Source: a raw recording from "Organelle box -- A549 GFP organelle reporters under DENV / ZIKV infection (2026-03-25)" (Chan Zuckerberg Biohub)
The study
Live A549 human lung adenocarcinoma cells, each well carrying one GFP-tagged organelle marker (NPM1, H2BC21, ACTB, SLC3A2 or G3BP1), were imaged in 3D every 6 h on a spinning-disk confocal in two uninfected wells, one Dengue-infected well and one Zika-infected well. The collection lets organelle markers and cell morphology be compared across conditions.

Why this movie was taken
It is one uninfected control field from well A5, among 17 control fields for this marker (wells A5 and B5), against 9 Dengue and 9 Zika fields. It was not chosen for what it shows. Left panel: GFP-tagged G3BP1, listed as a stress-granule marker, as a maximum projection that may not span the whole cell depth, gamma 0.7, fixed contrast; the brightest parts can saturate. Right panel: label-free phase of the same field, one plane, reconstructed from brightfield. 0.353 µm per pixel. Only 4 frames, at 0, 6, 12 and 18 h after the first; cells can move, divide or detach unseen between them. No correction for bleaching, drift or focus was added. Fields of one well may overlap and are not independent replicates.

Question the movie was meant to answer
Without virus, how is G3BP1 distributed in the cells, and do its distribution, cell shape or cell number change over 18 h?

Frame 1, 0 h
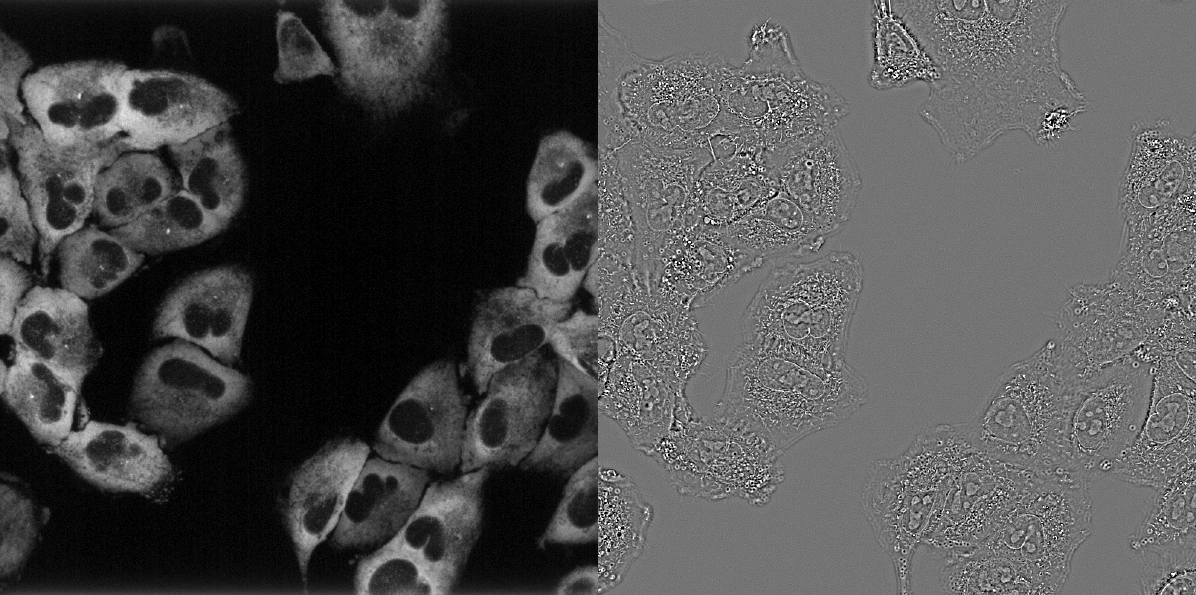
These A549 cells, a human lung adenocarcinoma line, are in a largely unstressed state, with G3BP1 dispersed through the cytoplasm and almost absent from the nuclei. G3BP1 is an RNA-binding protein. From other work, when translation initiation stalls and ribosomes run off, the exposed mRNA binds G3BP1 and drives it to condense into stress granules; while most mRNA is being translated, it stays soluble. Dengue and Zika are known to interfere with this response, so these uninfected cells set the baseline for G3BP1 distribution, morphology and cell number.

No cell shows the many scattered cytoplasmic foci of a full stress response. Several carry one or a few small bright puncta, often near the nucleus; these could be small G3BP1 assemblies or another compact structure, and one frame cannot tell. G3BP1 level differs between neighbours, probably through variable expression and cell thickness.

The cells form cohesive epithelial islands with open substrate between them, leaving room to spread or divide. Phase shows nucleoli and granular cytoplasm, and thin lamellae at free edges where G3BP1 is faint, probably because little cytoplasm lies there. Many nuclei are bent or lobed, and some cells seem to hold two, plausible in this aneuploid cancer line. I see no clearly mitotic cell.

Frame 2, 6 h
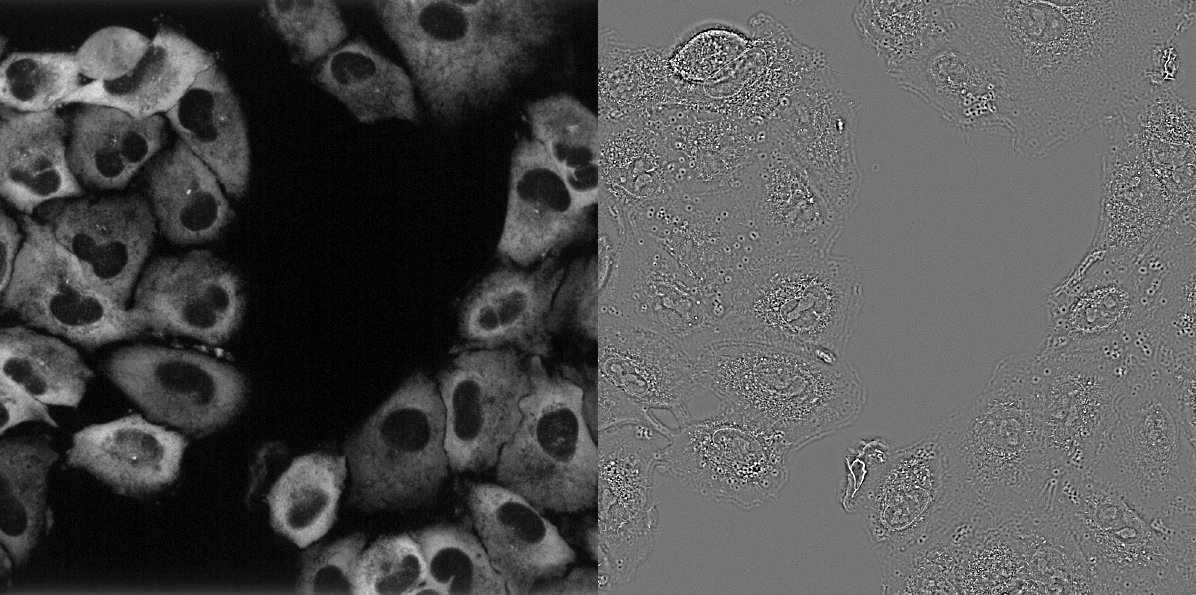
The island has become more continuous as its cells moved and spread, while G3BP1 has stayed mostly soluble. The gap that separated the upper cluster of the left island from the pair below is now largely filled by flattened cells, though the wide lane between islands stays open. Migration and spreading probably account for this, but six unseen hours prevent matching every cell.

One cell at the top of the left island has rounded up: phase shows a strongly refractile outline, and G3BP1 fills it with no dark nucleus, only a mottled, somewhat dimmer middle. This fits mitosis, when nuclear envelope breakdown lets cytoplasmic protein mix throughout the cell and condensed chromatin leaves only patchy exclusion. No chromosomes are resolved, so a cell rounding before detachment, or cytoplasm over its nucleus, remains possible.

Single or few G3BP1 puncta still lie near many nuclei, often at an indentation. Their recurrence without widespread granules argues for a routine perinuclear structure or small assembly rather than a mounting stress response.

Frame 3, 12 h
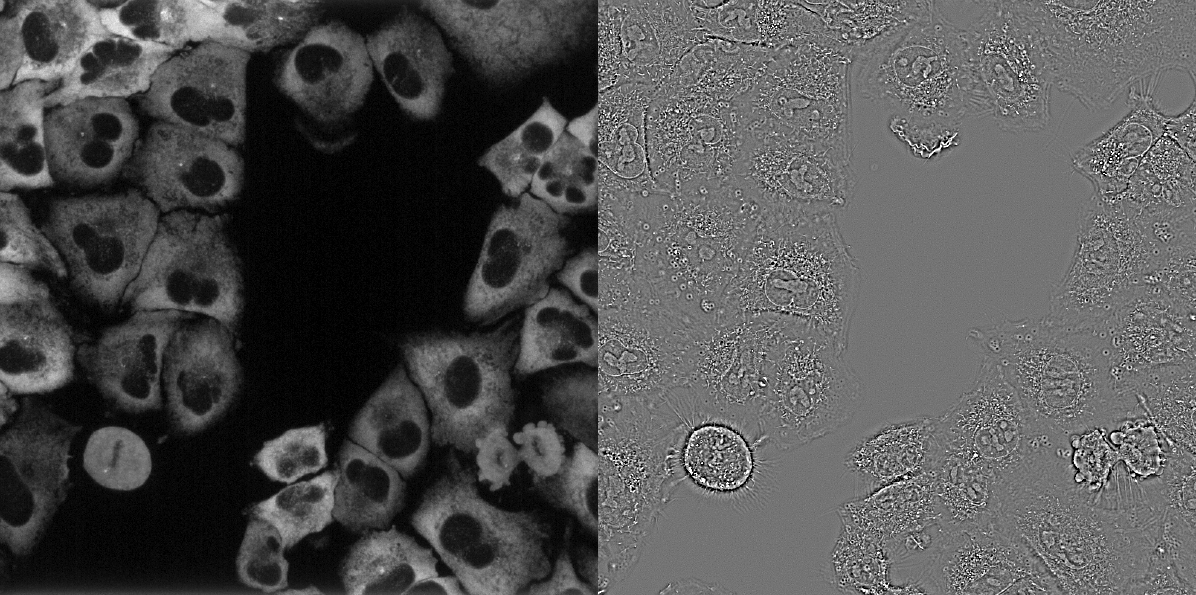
The uninfected cells are proliferating, and G3BP1 stays soluble even as they divide. Below the left island, a cell has rounded into metaphase, probably the bright cell that lay there at 6 h. G3BP1 fills it apart from a narrow bar, the chromosome plate seen edge-on: with the envelope dismantled, cytoplasmic protein mixes everywhere but the packed chromatin. One compact bright punctum remains near an end of the plate, so at least one such structure is present in mitosis. Phase shows fine retraction fibres holding the cell to the substrate. This clear example strengthens the mitotic reading of the 6 h rounded cell without proving it.

In the right island, two compact, blebbing cells are finishing division. A narrow cytoplasmic bridge still joins them, and each holds a small dark bar, most likely the separated chromosome masses of telophase; the blebs probably reflect cortical contractility. At the lower tip of that island two equally bright cells lie where one lay at 6 h, and just above the metaphase cell two neighbours occupy the place of one large cell, both probably after unseen divisions.

The lane between islands remains open: the right island's edge has crept forward in places while the left island's has hardly moved. Interphase cells still show only sparse puncta, so neither growth nor mitosis has brought on widespread granules.

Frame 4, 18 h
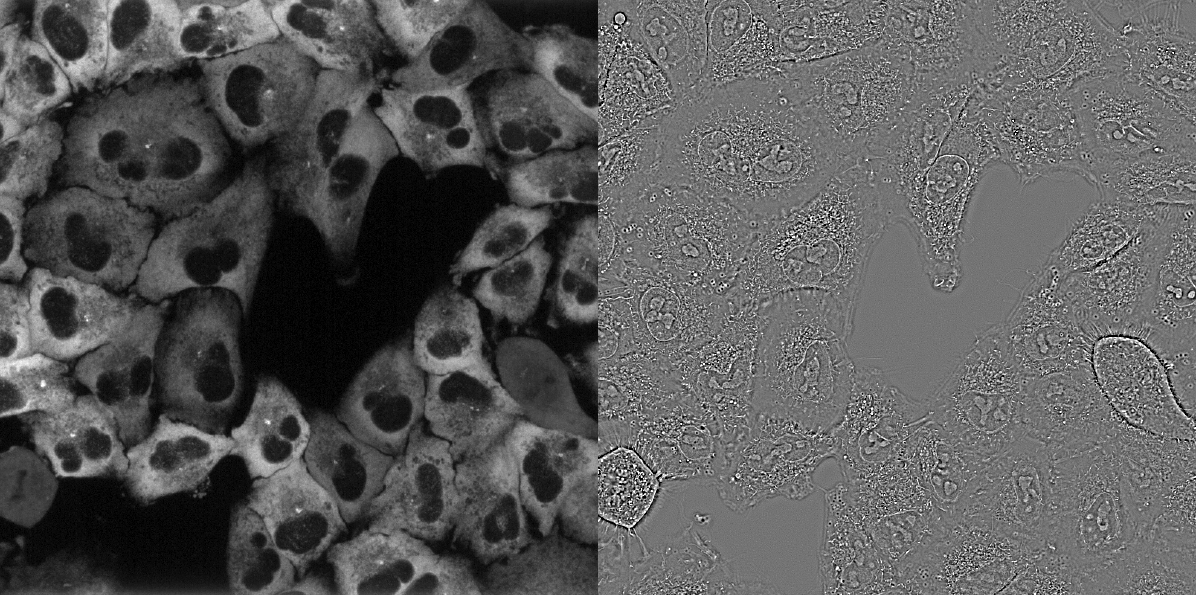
The uninfected cells are closing the lane between islands by both migrating and multiplying. The islands now join above and below a shrinking pocket of bare substrate. From the upper rim, a cell extends a tapered process whose ruffled tip lies about 45 µm farther into the lane than the ruffled edge seen above it at 12 h; if this is the same cell, it has kept crawling the same way.

Division continues. The earlier metaphase cell has gone, and two bright, spread cells on either side of its place are plausible daughters. At the left edge, a dimmer rounded cell shows a dark plate, probably a new metaphase, perhaps from the dim spread cell there before. On the right, a refractile teardrop-shaped cell has no sharp dark nucleus, only a dim middle with darker patches, as expected if its nuclear envelope has broken down and chromosomes are not yet aligned; early mitosis is probable. The blebbing pair has given way to flat cells, as daughters do after cytokinesis.

In the left island, one very large cell with two nuclei, one of them lobed, now occupies the place of two neighbours whose nuclei looked much the same at 12 h. The two may have fused, but displacement by a cell that was already binucleate cannot be excluded.

G3BP1 remains soluble and cytoplasmic. Compact puncta, clearest beside nuclei in brighter cells, persist without widespread granules. Over 18 h, cell number and crowding rose without a visible stress-granule response.

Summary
G3BP1 is an RNA-binding protein that, in other work, condenses into stress granules when untranslated mRNA accumulates. In these uninfected A549 cells it stayed soluble in the cytoplasm while the population spread and divided. At 0 h the cells formed separate islands, with dark nuclei and only sparse puncta. By 6 h the left island had become more continuous, and one cell had rounded up, probably for mitosis. At 12 h a metaphase cell excluded G3BP1 from its chromosome plate, showing how loss of the nuclear envelope lets cytoplasmic protein mix through the cell. A blebbing pair, still joined by a bridge and each holding a small dark chromatin bar, was finishing cytokinesis. By 18 h the islands met around a shrinking pocket of bare substrate, one cell reached into it with a tapered process, another probable metaphase had appeared, and one large binucleate cell occupied the place of two neighbours. Migration and division probably worked together, leaving the cells more crowded but without widespread granules. Most transitions fell within the unseen six-hour gaps.

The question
This movie answers partly. All four frames show diffuse cytoplasmic G3BP1, nearly absent from interphase nuclei, with sparse puncta and no widespread granules. Bright puncta stayed at 1.1 to 1.7 per 1,000 µm² of cytoplasm, with no steady rise; the same count in one Dengue field, where granule-filled cells are plain to see, went from 1.6 at 0 h to 3.7 at 18 h. G3BP1 distribution changes clearly only in rounded, dividing cells (6, 12 and 18 h), where it fills the cell apart from the chromatin when that is visible. Cell shape changes with spreading, rounding and crowding. Visible cells, counting those cut by the field edge, rise from about 33 at 0 h to about 49 at 18 h, and the covered area from about 62% to 91%, though cells entering or leaving the field also affect this. Brief granules between frames, or outside the projected depth, could be missed. One field cannot represent all the controls, and one Dengue field cannot establish what infection does.

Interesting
1. Compact G3BP1 puncta recur beside nuclei, often at an indentation. They could be small RNA–protein assemblies, or tagged protein near the centrosome or at a lysosome, where G3BPs are reported to act when stress granules are absent [PMC8586448]. In the 12 h metaphase cell one lies near an end of the plate rather than at an expected spindle pole, which argues weakly against the centrosome. Their recurrence is clear, their identity unknown. Co-staining for poly(A) RNA, TIA1, pericentrin and LAMP1, plus cycloheximide, would separate these.

2. Many nuclei are lobed, and some cells seem to contain several nuclear bodies, including a large cell at 18 h with two nuclei, one of them lobed. This could reflect failed cytokinesis, missegregation or deep folding. The large cell might instead be a fusion: it fills the place of two 12 h neighbours and its nuclei resemble theirs, but six hours went unseen. The shapes are clear, while true multinucleation is uncertain in a projection. Imaging DNA, lamin and membrane every few minutes would show the origin.

3. G3BP1 stays largely soluble in the dividing cells, which show isolated puncta but no widespread granules. Mitosis may disfavour assembly, or simply supply no trigger; the kinase DYRK3, reported to promote disassembly of stress granules and of splicing speckles at mitotic entry [PMC8097338], is one possible route. The lack of widespread granules is fairly secure, the resistance only a guess. Arsenite on synchronised mitotic and interphase cells would test it.

